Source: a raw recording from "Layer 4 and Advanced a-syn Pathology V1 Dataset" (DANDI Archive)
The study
Alpha-synuclein preformed fibrils, which seed Lewy-like aggregates, were injected into mouse primary visual cortex (V1), and neuronal calcium was later imaged there in vivo, in layer 4 (3-6 months after injection) and at an advanced stage in another mouse line.

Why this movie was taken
It is one of many runs collected to follow V1 activity, not chosen for what it shows. Live Scnn1a-Cre:GCaMP8s mouse 1157, 5 months after injection; fibrils or control is not stated. It is a spontaneous activity run; no stimulus times are given. Two-photon imaging of GCaMP8s, mainly in layer 4 excitatory neurons: brighter when they fire; aggregates are not labelled. Left: fluorescence, fixed contrast. Right: same field, rise above each pixel's 30th percentile in this clip (dF/F), black 0% to white +64%; fine speckle is noise, embossed edges are tissue motion. Raw rate 10 Hz, 4 frames averaged, so 0.4 s per frame; 150 frames, 0-59.6 s, an excerpt (raw frames 1591-2190 of 3000). Frames rigidly aligned and smoothed; bleaching not corrected. Brief events are blurred and decreases do not show on the right. Scale not recorded; orientation may be rotated or mirrored.

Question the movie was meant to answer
Which cells, if any, change in calcium signal during this run, when, and are changes isolated or shared across the field?

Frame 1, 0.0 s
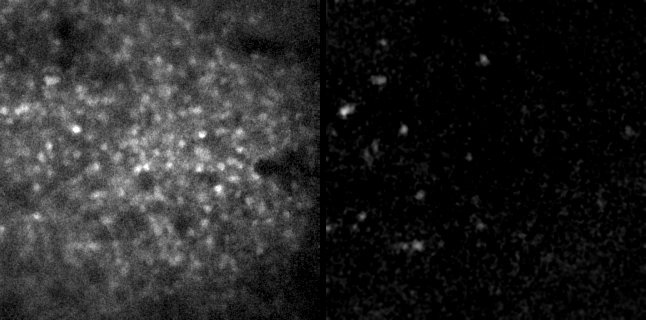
The tissue is primary visual cortex of a live mouse, where layer 4 excitatory neurons receive thalamic visual input, excite one another and pass activity to other layers, while inhibitory neurons, unlabelled here, normally keep that firing sparse. When a labelled neuron spikes, calcium enters through voltage-gated channels and binds GCaMP8s, which brightens quickly and then fades as calcium is pumped out. The densely packed bright spots are probably cell bodies over a haze of neuropil, and the dark, sharp-edged gaps are probably blood vessels, which carry no indicator and shadow the tissue beneath.

With no stimulus times given, the run probes ongoing activity five months after injection. Seeded alpha-synuclein could disturb synapses or excitability, but this mouse's treatment is unstated and aggregates are unseen, so no effect can be assigned.

At this moment the network is sparsely active: about ten cell-sized spots stand above their own baselines, the strongest well over half the display range, mostly on the side away from the dark vessel-like notch, while most of the field stays near baseline. Several bright cells show little dF/F, so resting brightness reflects indicator level or steady calcium as well as firing. These transients may have begun before the clip, so shared onset cannot yet be judged.

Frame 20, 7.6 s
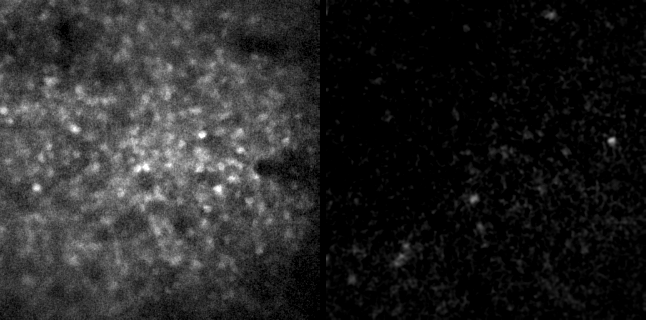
Layer 4 activity is turning over from one small set of neurons to another, rather than rising or falling as a network. Most cells active at the start, including the strongest, lose much of their GCaMP8s signal within about 1.2 s, consistent with calcium being cleared after firing stops. One small cluster instead brightens again at 2.4-4.0 s and is near baseline by 7.6 s, probably from renewed spiking. A neighbouring pair farther from the vessel notch peaks near 5.2 s, then weakens. A central cell and one near the field margin start rising by about then, and both remain elevated at 7.6 s; a cell beside the notch joins at 6.8 s and is still bright.

These staggered times argue against one field-wide burst, though adjacent cells may share input. The field brightens by about 10% at 3.2 and 4.8 s, each time for only a frame or two and with few somata joining, so this could be brief neuropil activity or brightness fluctuation. One soma brightens by about 40% in raw fluorescence at 2.0-2.4 s while its neighbours do not change, so it probably starts firing rather than coming into focus; it shows little dF/F because its baseline is taken over the whole clip.

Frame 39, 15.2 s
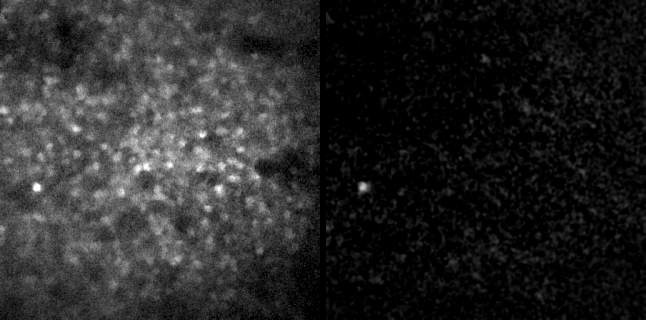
Layer 4 activity narrows to essentially one strongly active neuron. The cells raised at 7.6 s drop out first: the marginal cell and the one beside the vessel notch are near baseline by 10.0 s, while the central cell and the small cluster leave only faint signal, consistent with spiking stopping and calcium being cleared.

Between 11.2 and 12.8 s, an already bright soma far from the notch rises sharply. It is strongest near 14.0 s and still high at 15.2 s. GCaMP8s usually decays within about a second, so a signal held for at least 2.4 s probably reflects repeated spiking. Its neighbours stay near baseline, arguing against a depth shift or shared local drive strong enough to recruit them.

Weak field-wide rises at 8.8 and 11.2 s vanish in the next sampled frames. Brief neuropil activity is possible, but so are brightness fluctuation or motion, so they are not secure evidence of synchrony.

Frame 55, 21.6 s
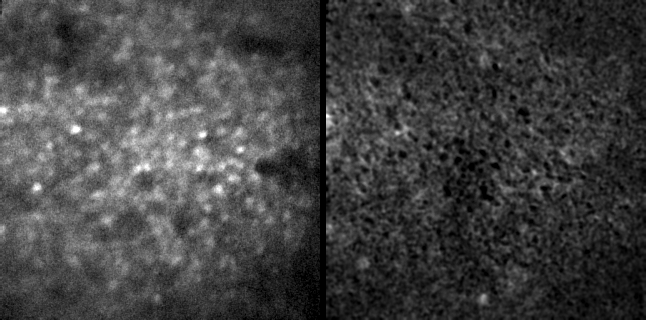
The same strongly active layer 4 neuron fires in separate bouts, while a few distant cells join on their own schedules. Its GCaMP8s signal falls from 15.2 s to near baseline at 17.2 s, returns at 18.4 s and is strong again at 19.6 s, then fades by 20.4 s. This suggests a pause that let calcium clear, followed by renewed spiking. Two weaker cells farther toward the field edge are also raised at 18.4 and 19.6 s, and both stay above baseline to 21.6 s, so they probably keep spiking. A few other cells rise weakly only at 20.4 s. The overlap at 18.4 s could reflect shared input or chance.

A broad rise starts at 20.8 s, with somata still in focus, and keeps growing to 21.6 s. At 21.2-21.6 s the tissue also moves: somata blur, and many become dark pits against the lifted background. The movement therefore explains the pits better than it explains the rise, which began first; shared neuropil activity is plausible, and so is movement-related arousal, although no behaviour is shown. The field-wide rise at 17.2 s lacks that blur and is brief, so neuropil activity or brightness fluctuation remains possible.

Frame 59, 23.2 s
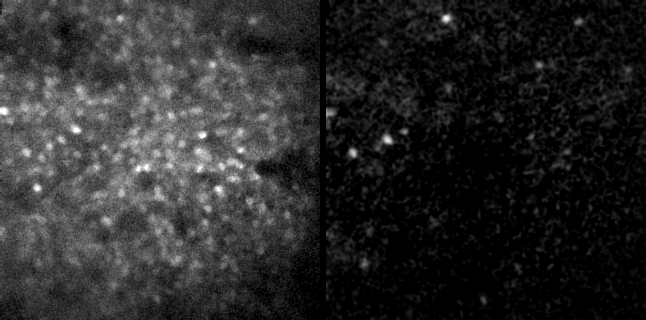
Layer 4 moves into a brief, broader bout in which many neurons fire close together, but not in unison. About twenty cells stand above their surroundings at 22.0-22.4 s, against one to six over most of the previous ten seconds. By 22.0 s, two neighbouring cells far from the vessel notch and one distant cell near another vessel show strong GCaMP8s rises. A third cell beside the pair is strong by 22.4 s. The distant cell and one of the pair then fade, while the other two stay high through 23.2 s, probably through continued spiking. A cell near the field margin starts only at 22.8 s and strengthens as others decline. This staggered recruitment fits shared input or a loose network event better than chance overlap.

The broad rise outlasts the blur, reaching about 20% at 22.0-22.4 s with somata back in focus, and coincides with the recruitment, so shared neuropil activity is plausible. Arousal is one possible source, but in darkness locomotion barely changed the activity of V1 excitatory neurons in layers 2/3 and 4 (PMC5030095), and lighting is not stated here. The near-complete loss of the rise by 23.2 s is abrupt, so residual motion or brightness fluctuation could still contribute.

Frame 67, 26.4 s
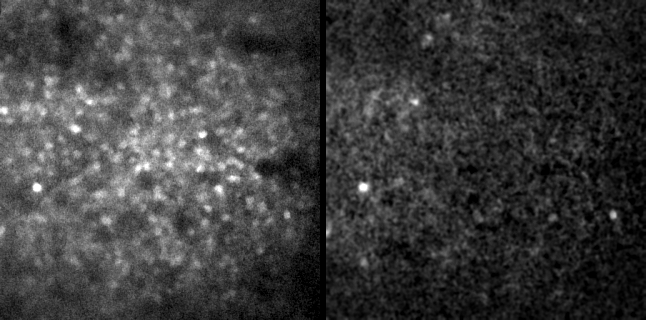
The clustered bout in layer 4 dies out cell by cell and a different, scattered set of neurons takes over. At 23.6 s the two strong cells far from the vessel notch are joined by weaker immediate neighbours in a short row, one of them bright in that frame only. By 24.4 s one of the strong cells and this brief recruit are back near baseline, but the other strong cell still holds about half its signal and is lost only by 25.6 s. The brief co-activation of the row fits local shared input, while the unequal offsets suggest that each cell stops spiking on its own. The marginal cell fades more slowly still, reaching a faint level by 26.0 s, perhaps because a few spikes continued.

An already bright soma then takes over. It is weakly raised from 24.4 s, strong at 26.0 s and stronger at 26.4 s, suggesting sparse spikes leading into a burst. Its close neighbours stay quiet. A distant cell beyond the notch, faint at 26.0 s, and another on the far side are also clearly raised at 26.4 s.

The field-wide rise at 26.4 s appears with somata still in focus and is densest on the side away from the notch. Shared neuropil activity is plausible, but one frame cannot exclude brightness fluctuation.

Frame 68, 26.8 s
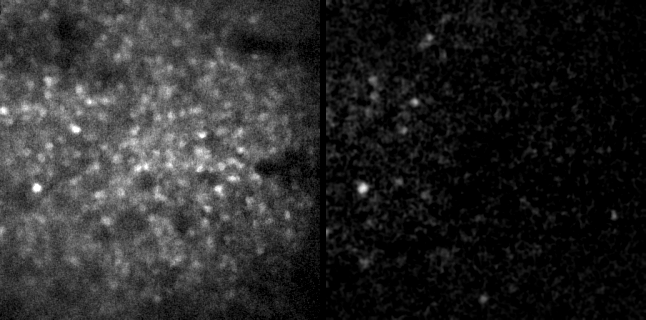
The shared rise in layer 4 collapses within 0.4 s, while individual neurons stay active. The haze is lost across almost the whole field, leaving only a trace on the side far from the vessel notch. GCaMP8s can fade this quickly after brief neuropil activity, but such an abrupt, nearly uniform fall fits brightness fluctuation or slight motion at least as well, so the neuropil reading at 26.4 s is weakened.

The strongly active soma remains high, and its contrast with its surroundings does not fall, so its burst probably continues. The distant cell beyond the notch loses about half its signal but stays above baseline, which suggests slower firing and partial clearance rather than silence.

Several weakly raised cells far from the notch now stand out. Some were faintly present within the haze, so they need not be new recruits. One isolated cell near a field margin rises again; it is the outermost cell that was active from 18.4 s and had faded by 25.6 s, so it resumes firing on its own schedule.

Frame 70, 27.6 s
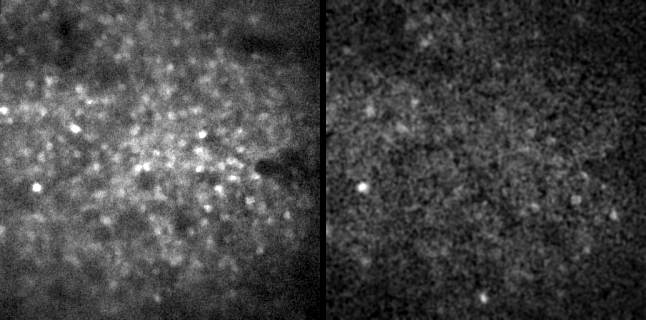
Layer 4 keeps a few neurons active on their own schedules while another broad rise passes over the field. The strongest soma stays high throughout. Its GCaMP8s signal has now been raised strongly for at least 1.6 s, which supports repeated spiking rather than one decaying transient. The isolated marginal cell, weakly raised at 26.8 s, also stays up and is clearly stronger at 27.6 s, even allowing for the raised background, so it probably fired again. One cell in the loose group far from the vessel notch appears only from 27.2 s, as others there fade, so membership within that group is changing. A cell beyond the notch stands out only at 27.6 s.

The field is still near baseline at 27.2 s, then rises almost everywhere within 0.4 s, less over the dark vascular area opposite the notch. Shared neuropil activity remains possible, but the notch edge and somata also look sharper and faint outlines appear, so a small tissue shift probably contributes.

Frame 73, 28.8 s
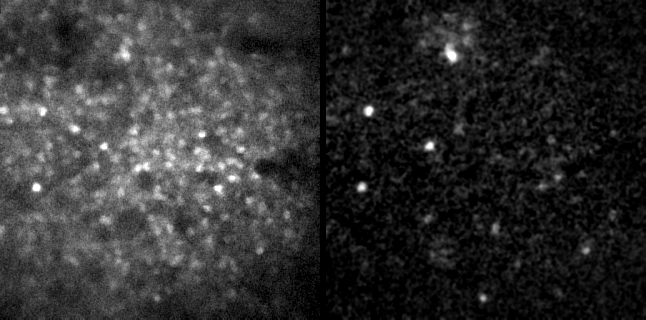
Layer 4 shifts from a diffuse rise to near-synchronous firing in a few separated neurons. By 28.4 s, three cells far from the vessel notch have strong GCaMP8s rises, and all remain high at 28.8 s. One was at baseline at 28.0 s, one was already weakly raised, and the third lay in faint haze, so they strengthened within the same 0.4 s, probably through spike bursts driven partly by shared input. Many cells between them stay quiet, so any such drive recruits selectively; chance overlap is still possible.

The third cell has a dimmer neighbour and a patch of local haze that persists while the surrounding field darkens, suggesting active nearby processes or out-of-focus neurons. The previously dominant soma dips at 28.0 s, partly recovers and stays raised, while the marginal cell weakens by 28.8 s.

The broad rise fades unevenly, lasting longer toward the notch before vanishing by 28.8 s. A uniform brightness fluctuation therefore fits poorly; neuropil activity or tissue motion remains possible.

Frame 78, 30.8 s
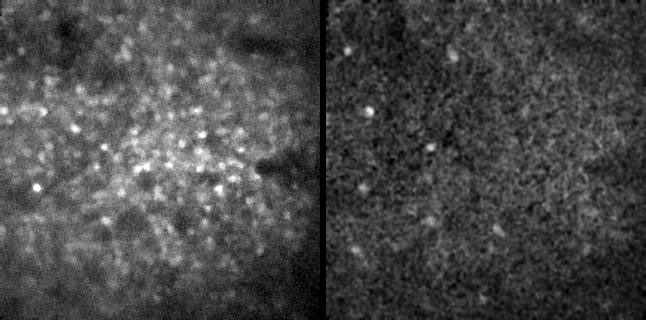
The near-synchronous bout in layer 4 winds down cell by cell. The neuron with surrounding haze fades first, dropping by 29.6 s as its local haze thins, while the other three strong neurons stay high to about 29.6 s and then weaken. All four are well below their peaks at 30.8 s even though the background has risen again, so the decline is real and probably reflects spiking that slows or stops while calcium is cleared. One neuron remains clearly raised, perhaps through a few more spikes, whereas another is almost lost in the background. Shared onset therefore did not bring shared offset.

A cell near the far vessel-rich corner is recruited by 29.6 s and stays raised, and a weak cell near a margin stands out only at 30.8 s.

The broad rise grows at 29.2-29.6 s, vanishes at 30.0-30.4 s and returns at 30.8 s, with steps the active somata do not follow. From 30.4 to 30.8 s the field brightens by nearly 20%, but the resting contrast of inactive cells by only about 6%, so a uniform brightness change cannot explain all of it. Diffuse fluorescence, in focus or from other depths, must contribute, and in layer 2/3 of V1 neuropil signals are coherent over at least 200 µm (PMC5519560). Neuropil activity, mixed with some brightness fluctuation, is the likelier reading.

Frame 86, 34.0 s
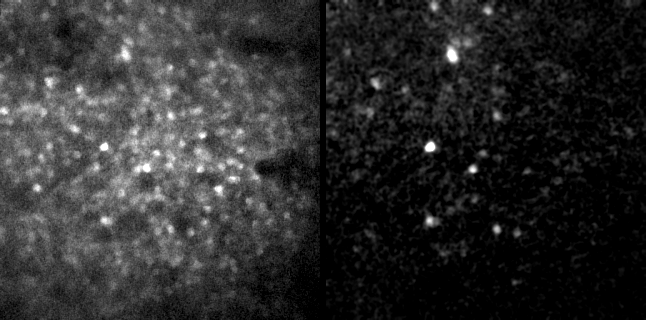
Layer 4 enters its broadest event so far, with recruitment in two waves. The number of raised cells grows from about ten at 30.8 s to about thirty by 32.8 s. By 32.0 s, central and neighbouring neurons show strong GCaMP8s rises, and by 32.4 s one more cell beside them joins. That cell weakens within about 0.8 s, whereas several neighbours stay high to 32.8 s and then decline slowly, consistent with brief firing in some cells and prolonged firing in others.

A second group follows as the first wanes. One soma, weakly raised and fading until 32.8 s, is very strong by 33.6 s, so it probably fired a fresh burst; the neuron with local haze seen at 28.8 s does the same. Both hold at 34.0 s, while two marginal cells stand out.

The broad rise stays near 20% from 31.2 to 32.4 s, is patchy, spans the first wave and fades gradually, latest away from the notch. That time course fits shared neuropil activity accompanying the recruitment, although scattered dark pits and embossed outlines at 31.2-32.4 s show that motion contributes.

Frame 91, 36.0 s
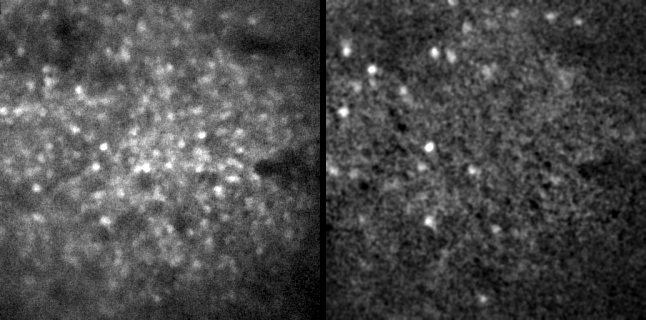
Layer 4 winds down to two clearly active neurons, then recruits a new scattered set as a broad rise returns. From 34.0 to 35.2 s most raised cells fade gradually, consistent with calcium clearance as spiking slows; the neuron with local haze weakens but is still bright. The other strong soma stays high throughout, now for at least 2.4 s, so it probably keeps spiking while its surroundings fall quiet.

The broad rise starts at 35.6 s and strengthens by 36.0 s. Several cells far from the vessel notch, faint or weak at 35.6 s, are then strongly raised, as is a neighbour of the hazy neuron; an isolated cell near the opposite margin also appears. A cell that had nearly faded brightens again, partly with the background. This near-synchronous recruitment fits shared input reaching selected neurons and neuropil.

Two small dark pits lie on somata that are among the brightest at rest. One is the soma that dominated at 14 and 26 s: it now sits near its own baseline while everything around it is lifted, so the pits probably mark neurons that are not taking part rather than a tissue shift.

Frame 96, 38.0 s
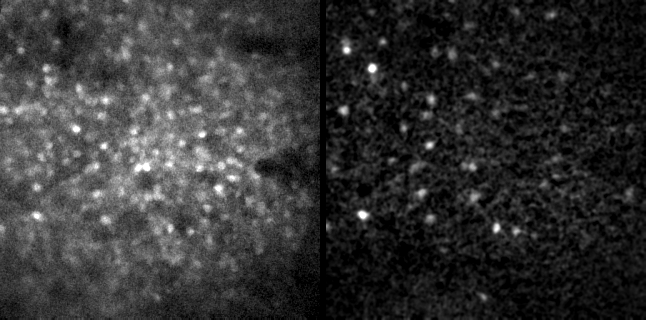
Layer 4 carries the recruited set forward and adds cells until about thirty-five are raised together at 37.2 s, the most so far. When the broad rise drops at 36.4 s, most neurons raised at 36.0 s remain bright, so firing explains them better than a passing focus shift. They then diverge. Three far from the vessel notch stay strong to 38.0 s, probably by spiking repeatedly, while a central cell weakens gradually and the isolated marginal cell peaks at 36.4 s and fades. Another neuron starts at 36.4 s, strengthens by 38.0 s and remains high.

The broad rise returns at 37.2 s, mainly across the middle of the field, and many moderately active cells appear with it. Most outlast its decline at 37.6 s, which fits shared input to neuropil followed by continued spiking or slower calcium clearance in somata. The population is still selective: a soma that had been one of the most active earlier stays dark against the lifted field at 36.8-37.6 s while its immediate neighbour fires strongly, and another that was dark at 36.0 s becomes active by 37.2 s. By 38.0 s some of the weaker recruits are fading.

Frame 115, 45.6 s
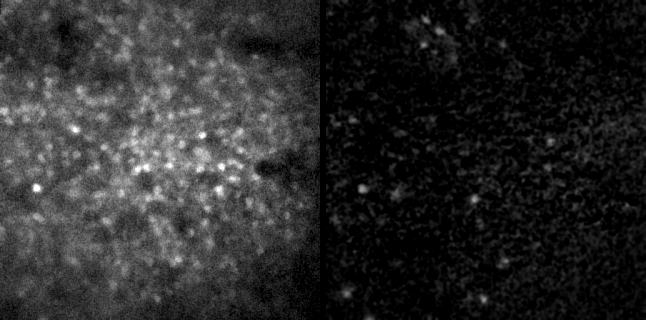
Layer 4 moves from its well-populated phase to near quiet, then starts a small new bout. One central neuron fires strongly at 38.8-39.2 s and is much weaker by 40.4 s while its close neighbours stay low, a brief transient consistent with spiking and then calcium clearance. Two cells nearby follow different courses, one joining at 39.2 s and the other strengthening by 40.4 s. The strong cells raised since 36 s stay up to about 41 s and then fade over roughly the same two seconds, so only a few of some twenty raised cells remain at 42.8 s. Shared drive that wanes would explain this common decline. A broad rise at 41.2-41.6 s, strongest in patches far from the vessel notch, could be shared neuropil activity. At 43.2 s one separate cell stands out clearly.

Between 43.2 and 44.0 s a bright soma that had dropped out of the previous bout jumps to a strong signal, together with a cell far from it, and then decays through 45.6 s; a small cluster beyond them also brightens. The pattern of inactive cells is the same as before, so these exchanges reflect changing firing rather than a slow focal shift. One weak marginal cell seen throughout probably spikes repeatedly.

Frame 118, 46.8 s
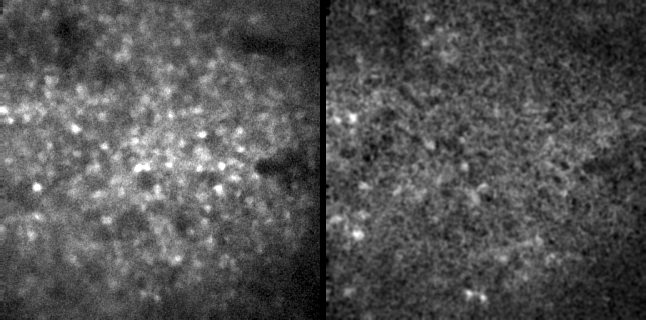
Layer 4 leaves its near-quiet state in another staggered bout, in which a broad rise accompanies firing in a few neurons. A neuron at the field margin, already weakly raised at 45.6 s, gains an active neighbour at 46.0 s. Both strengthen at 46.4 s and stay raised, so repeated spiking driven by shared local input is plausible. Far from the vessel notch, two separate groups are only faint at 46.4 s, then several of their somata rise strongly together by 46.8 s. The large gap between them favours shared input over purely local spread.

Meanwhile the two clearest neurons at 45.6 s fade, the central one first, even as their surroundings brighten, which fits calcium clearance as spiking stops.

The broad rise appears at 46.0 s, eases slightly and is strongest at 46.8 s. Shared neuropil activity would explain its coincidence with the recruits, but dark pits, streaks and a shifted field edge show that the tissue is moving, so synchrony remains provisional.

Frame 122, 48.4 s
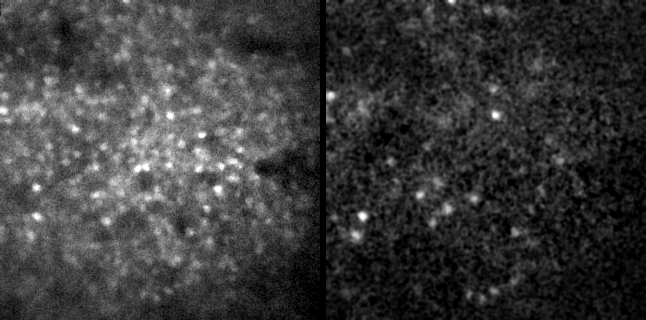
Layer 4 carries the bout into a second wave, in which many cells are recruited as the first set fades. The marginal pair weakens from 47.2 s and is faint by 48.0 s. The two groups that rose together at 46.8 s survive the partial loss of the broad rise at 47.2 s, which makes firing likelier for them, but then diverge: one pair fades to a weak row by 48.4 s, while a strong soma in the other is joined at 47.6 s by an adjacent neuron that outlasts it.

Between 47.6 and 48.0 s the number of raised cells doubles, to just over twenty. At least three are neurons nearer the field centre that rise almost together, after only faint signal in two of them; a cell at the field margin rises as sharply, and a separate soma joins and is stronger still at 48.4 s. So many onsets within one frame fit shared input that reaches selected cells across the field, densest in the central group. The broad rise returns at 47.6-48.0 s and halves by 48.4 s, yet these somata stay raised. Brief neuropil activity followed by slower somatic clearance is possible; embossed outlines near the notch at 47.2 s show motion too.

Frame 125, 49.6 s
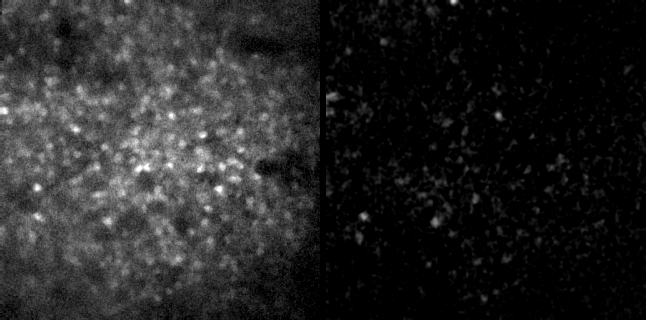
Layer 4's bout winds down cell by cell, and one neuron holds on as its neighbours drop out. In the central group, most members weaken by 48.8 s and are faint or lost by 49.2 s, consistent with calcium clearance as firing stops. One member instead strengthens at 48.8-49.2 s and is still raised at 49.6 s, so it probably kept spiking after the shared recruitment ended. The separate soma that peaked at 48.4 s declines steadily, while a weaker cell next to it holds until 49.2 s and is nearly gone by 49.6 s. Far from the vessel notch, one of the strong pair fades faster than the other.

The surroundings hold steady to 48.8 s, then fall in two steps to slightly below baseline almost everywhere by 49.6 s. Raw fluorescence dims too and somata soften, so a focal shift or brightness loss probably exaggerates the last fall; it need not mean the network was silenced.

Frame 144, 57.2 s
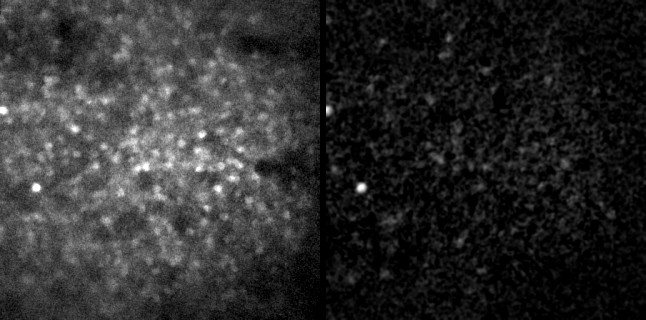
Layer 4 passes from a small local bout into near quiet, then one neuron fires alone. The neuron that outlasted the previous bout is near baseline by 50.8 s. A cell at the margin far from the vessel notch jumps at 50.4 s and is strongest to about 53 s, then falls to about half by 54.8 s and stays above baseline to 57.2 s. A sustained burst followed by sparser spiking is likely, although at the field edge a small tissue shift could help hold this signal up.

By 52.0 s a close pair nearby, one member already weakly raised at 50.8 s, and a group at another margin are active together. Both weaken by 53.6 s and are nearly lost by 54.8 s. Streaks at 52.0 s show motion, but the persistence of these cells favours firing, perhaps with shared input.

Faint regional rises at 53.6 and 56.0 s recruit almost no somata. Between 56.4 and 57.2 s, one isolated soma jumps from baseline to very strong while its neighbours stay quiet, which fits a private spike burst rather than a network event. It is the same cell that dominated near 14 s, at 26-30 s and again at 44 s, so this neuron fires repeatedly with or without company.

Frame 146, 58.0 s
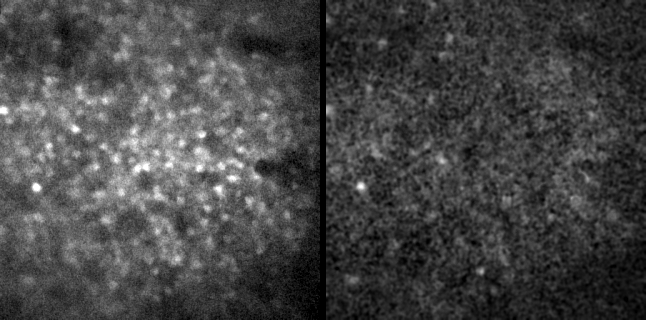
Layer 4's lone active neuron is winding down as a new broad rise spreads, with almost no somata joining in. Its GCaMP8s signal is still strong at 57.6 s and clearly weaker by 58.0 s, even though its surroundings have brightened. This fits a short spike burst followed by calcium clearance. The long-raised marginal cell continues at its reduced level, with no clear new decline, and is merely harder to see above the haze at 58.0 s; its position at the field edge leaves a tissue shift possible.

The broad rise is faint at 57.6 s, mainly on the notch side, and covers most of the field by 58.0 s. Only a central cell, already weakly raised at 57.2 s, and one distant small cell stand out within it. Subthreshold or distributed neuropil activity could produce this, but thin streaks beside the notch show motion, so a slight focal shift probably contributes.

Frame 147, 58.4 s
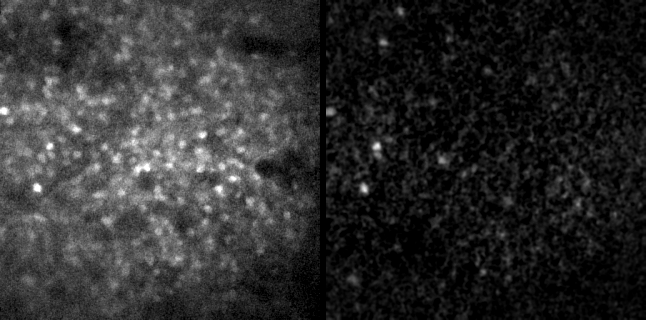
Layer 4's broad rise collapses within 0.4 s while a few neurons stay active and one probably fires anew. Far from the vessel notch, a soma close to the lone active neuron jumps from faint haze to a strong GCaMP8s rise, with a weaker signal directly beside it. It also brightens in raw fluorescence as its surroundings dim, which favours a fresh spike burst over lost background alone.

The lone neuron remains clearly raised, so its decline has slowed, perhaps through a few more spikes. However, its soma has moved slightly and its dF/F signal has become lopsided, so displacement may add to it. The central cell outlasts the haze, while the distant small cell nearly fades. Two cells near another margin stand out more clearly, though both were already faintly raised.

The field dims by about 11% while the resting contrast of inactive cells falls by only about half as much, so the loss is probably a mixture of brightness fluctuation or motion and fading diffuse fluorescence, some of it perhaps neuropil. The marginal cell is distinct again once the haze has gone.

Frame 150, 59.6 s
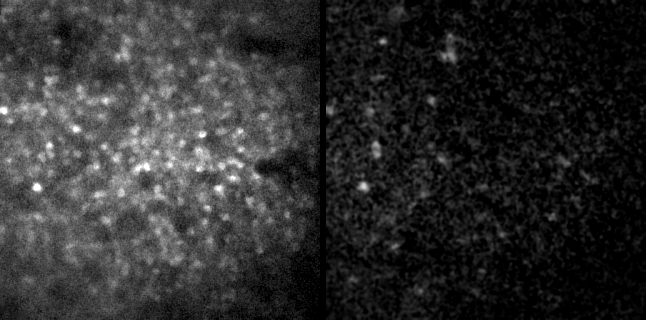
Layer 4 ends the clip with another change of active neurons. The soma that jumped at 58.4 s fades over the next 0.8 s even as its surroundings brighten, while the weaker signal beside it persists to 59.6 s. This fits a short spike burst followed by calcium clearance. The central cell also weakens. The lone neuron dips at 58.8 s and then recovers, and it keeps rising at 59.6 s after the field has dimmed again, so renewed spiking is likelier than a background effect.

Farther toward a margin, a small cluster brightens from 58.8 s and is clearest at 59.6 s, after the background has dropped. Firing that recruits two or three adjacent cells, perhaps through shared input, is plausible. A separate cell nearer the field centre also stands out by the end.

The broad rise at 59.2 s is nearly uniform and comes with streaks near the notch, so motion or brightness fluctuation probably dominates. Its remnant at 59.6 s, mainly on the side away from the notch, could include neuropil activity. Activity therefore ends sparse, staggered and locally grouped, with about ten raised cells, well below the shared recruitment of 32-40 s.

